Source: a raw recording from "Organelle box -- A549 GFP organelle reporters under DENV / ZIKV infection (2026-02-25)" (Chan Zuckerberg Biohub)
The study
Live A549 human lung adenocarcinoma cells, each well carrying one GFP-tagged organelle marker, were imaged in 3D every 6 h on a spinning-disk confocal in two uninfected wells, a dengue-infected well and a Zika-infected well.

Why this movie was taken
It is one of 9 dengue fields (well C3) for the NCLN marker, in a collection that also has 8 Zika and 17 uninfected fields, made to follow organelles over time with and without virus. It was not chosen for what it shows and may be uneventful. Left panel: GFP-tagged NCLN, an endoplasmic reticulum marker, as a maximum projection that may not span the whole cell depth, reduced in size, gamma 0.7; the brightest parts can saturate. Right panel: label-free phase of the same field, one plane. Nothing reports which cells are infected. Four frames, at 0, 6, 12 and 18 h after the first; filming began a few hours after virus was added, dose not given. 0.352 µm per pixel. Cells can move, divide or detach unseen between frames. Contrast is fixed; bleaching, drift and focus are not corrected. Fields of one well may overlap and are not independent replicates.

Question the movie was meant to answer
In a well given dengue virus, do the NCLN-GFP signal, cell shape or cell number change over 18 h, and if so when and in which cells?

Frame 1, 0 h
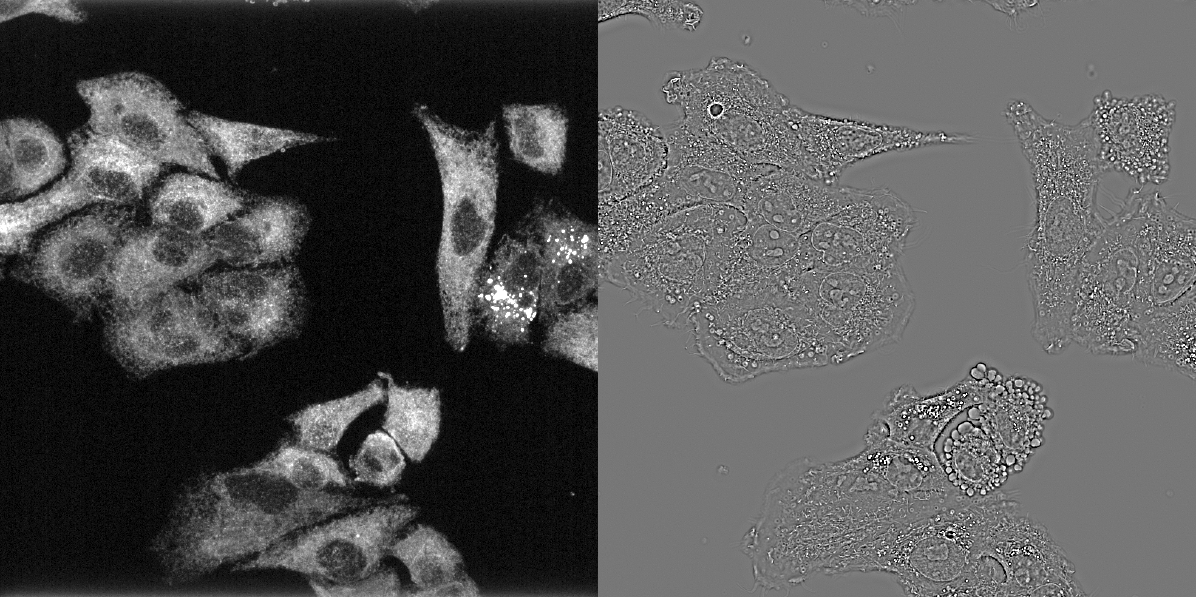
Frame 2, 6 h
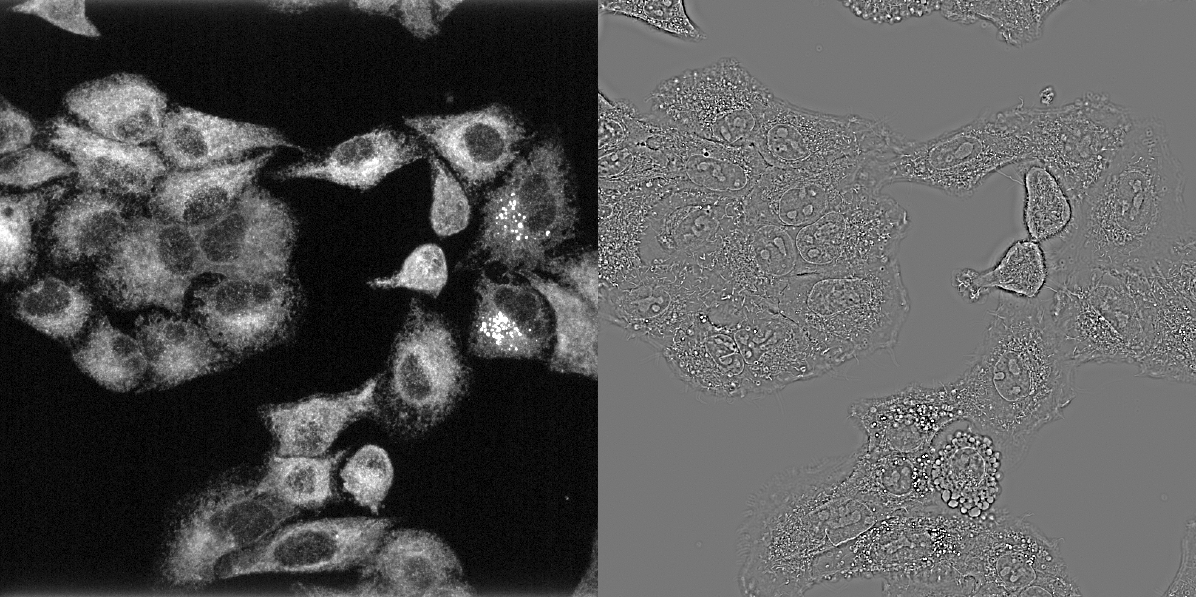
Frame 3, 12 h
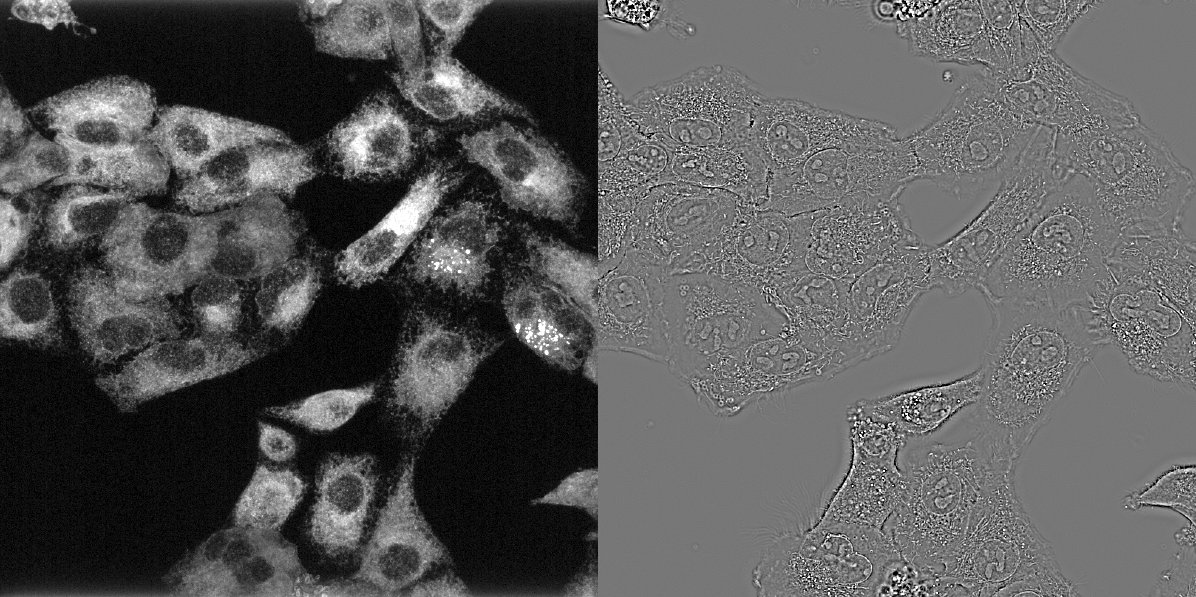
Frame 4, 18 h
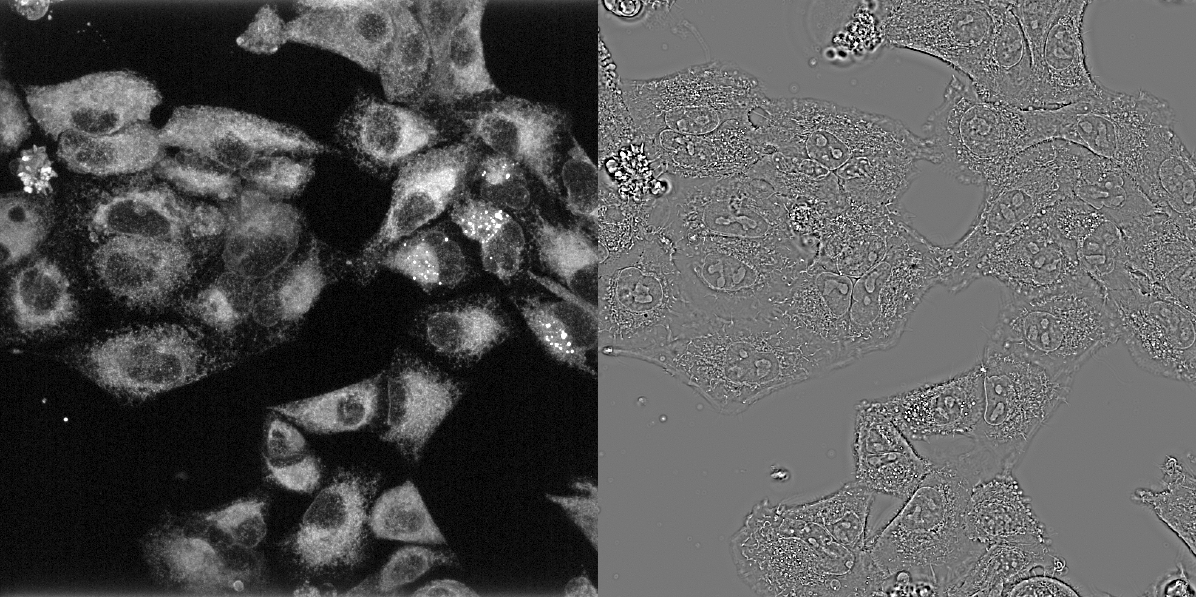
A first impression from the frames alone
Some A549 cells condense their ER into a dense patch on one side of the nucleus, most clearly from 12 h. Seen: NCLN-GFP is a fairly even perinuclear meshwork in most cells at 0 h. By 12 h the bridging cell and several neighbours hold a dense one-sided patch, and more cells right of the gap do at 18 h. Earlier measurements in the notes put compact patches at about 0.3, 0.7, 1.3 and 1.3% of cell area, against at most 0.14% at the end in three uninfected fields. Known: flaviviruses gather ER into perinuclear replication compartments. Inference: the cell-to-cell patchiness would suit partial infection, but migration, division, cell thickness and well differences remain open.

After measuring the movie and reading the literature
Dengue-well cells gather ER beside the nucleus
In two filmed fields of one well given dengue virus, about one cell in eight (10 of 78, scored by eye) had its endoplasmic reticulum gathered in a dense clump beside the nucleus by 18 h, against 1 of 123 cells in three uninfected fields; the same change is already published for dengue-infected cells, and nothing in the film shows which cells are infected.

The decisive tests cannot be run here: no viral marker, one dengue well, and only a projection. What follows is a difference between fields, with infection as an inference.

At the start most cells have an even ER meshwork. By 12 h six cells of the main movie, including the one that bridges the gap, have a dense NCLN-GFP mass on one side of the nucleus. The bridging cell's peak over its surroundings rises from 2.31 to 2.79 between 6 and 18 h, although its peak brightness falls after 12 h. The observation is real but belongs to a minority of cells.

Two things must be kept apart. Diffuse one-sided ER is ordinary: it rises in uninfected fields too, from 6/87 to 14/123 cells. Compact patches were scored in no cell at 0 h, and at 18 h in 10/78 dengue, 5/34 Zika and 1/123 uninfected cells; the main movie alone gives 3/37. I had seen the movies before scoring. An unsupervised measure agrees: a peak/surround ratio above 2.8 at 18 h in 15/88, 7/36 and 2/144 local maxima, against 1/70, 1/33 and 1/92 at 0 h, with granules and debris still included. Other measures were weaker. The area figures of the first reader hold only at a strict threshold, and a compactness detector found more in one control than in dengue at 6 h.

The best sequence is in a second field of the same well: 4 of 4 stationary neighbours gain a patch by 6 h. One was already polarised at the start, and the group does not tighten further after 6 h. Two of the four pass through a ring with a dim core, but rings also turn up in controls.

The likely explanation is the known flavivirus replication compartment. In the nearest paper, Zika and DENV-2 condense ER into a toroidal viroplasm beside an indented nucleus (PMC8699624). Live imaging has shown ER converging on perinuclear compartments in Zika infection, dengue being stated to behave alike (PMC10754076), and perinuclear ER signal rising with a dengue protease reporter (PMC9640912).

The main rivals are ordinary ER polarity, well differences, and the maximum projection, which could make a thick region look dense. Saturation, bleaching and focus are unlikely because patched and even cells share a frame.

This is an ordinary, probably viral, effect seen with a new marker in live A549 cells. dsRNA and NS3 staining in replicate wells, with the 3D stack, would settle it.

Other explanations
1. Ordinary polarised or centrosome-centred ER, cell thickness, crowding. Probably explains the diffuse one-sided ER (14/123 uninfected cells at 18 h) and a left-island patch at 0 h that had dispersed by 6 h. Less good for compact patches (10/78 versus 1/123). About 18% as the main cause.
2. Well differences (density, medium, clone). Cannot be tested with one well per virus; equal absence at 0 h and a like change in the Zika well argue against. About 9%.
3. Imaging. The maximum projection could brighten thick or rounded parts and make a patch without ER gathering; that is not excluded, and phase is a single plane. Focus, bleaching and display are less likely: patched and even cells share a frame, mean cell intensity falls in all six fields (DENV7 0.278 to 0.245), saturation is at most 0.3% of pixels. About 3%.
4. Bright granular cells right of the gap are present at 0 h and are a separate matter that inflates the area and ratio counts.

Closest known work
Nearest, PMC8699624 (opened, passages): Zika condenses ER of SNB19 cells into a compact, mostly toroidal viroplasm beside a bean-shaped nucleus (23% of infected cells at 12 h, 79% at 24 h), with the centrosome closely associated; DENV-2 forms similar toroids, mature at 48 h. Same: position, compact shape, virus kind. Differs: infection-stained SNB19 cells, KDEL/calnexin; dengue shown fixed at 24 and 48 h (captions of Fig. 1f,g suggest this; figures not seen).
PMC10754076 (opened, passages): live imaging shows Zika gathering ER in perinuclear main replication compartments from about 16 h (50.9% of ER versus 26.7% in control regions); DENV stated to do the same (Fig. S2B-E, not seen). Differs: mainly Zika, HeLa named for the time-lapse, other ER marker.
PMC9640912 (opened, passages): live DENV time-lapse in U2OS; perinuclear ER intensity rises with a viral protease reporter and not in mock. Differs: intensity, not patch shape; infection is reported.
PMC7708840 (opened, passages): dense crescent of ER overlapping dsRNA in fixed Zika-infected U87 cells; central ER is also bright in mock cells.
PMC7505659 (not opened; abstract): Nicalin is part of a multipass translocon. PMC12968617 (not opened; abstract): vimentin cage in DENV/ZIKV infection.
Left as new: only the marker (NCLN) and live A549 cells.

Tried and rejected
Area above local mean: rejected, a crowded control scores like dengue at loose thresholds. Automatic nucleus finding: failed, marked cell gaps. Compactness detector: right trend at 12-18 h but a control led at 6 h and debris and corners are included. Ring detector: not specific to dengue. Redistribution test on the 4-cell group: concentration rises once, 0 to 6 h, then stays flat while total signal goes 3260, 3781, 3710, 2749, so it does not settle movement against loss. A check was a script error, rerun as a check. Literature leads without result: NCLN as a dengue host factor, archive paper.

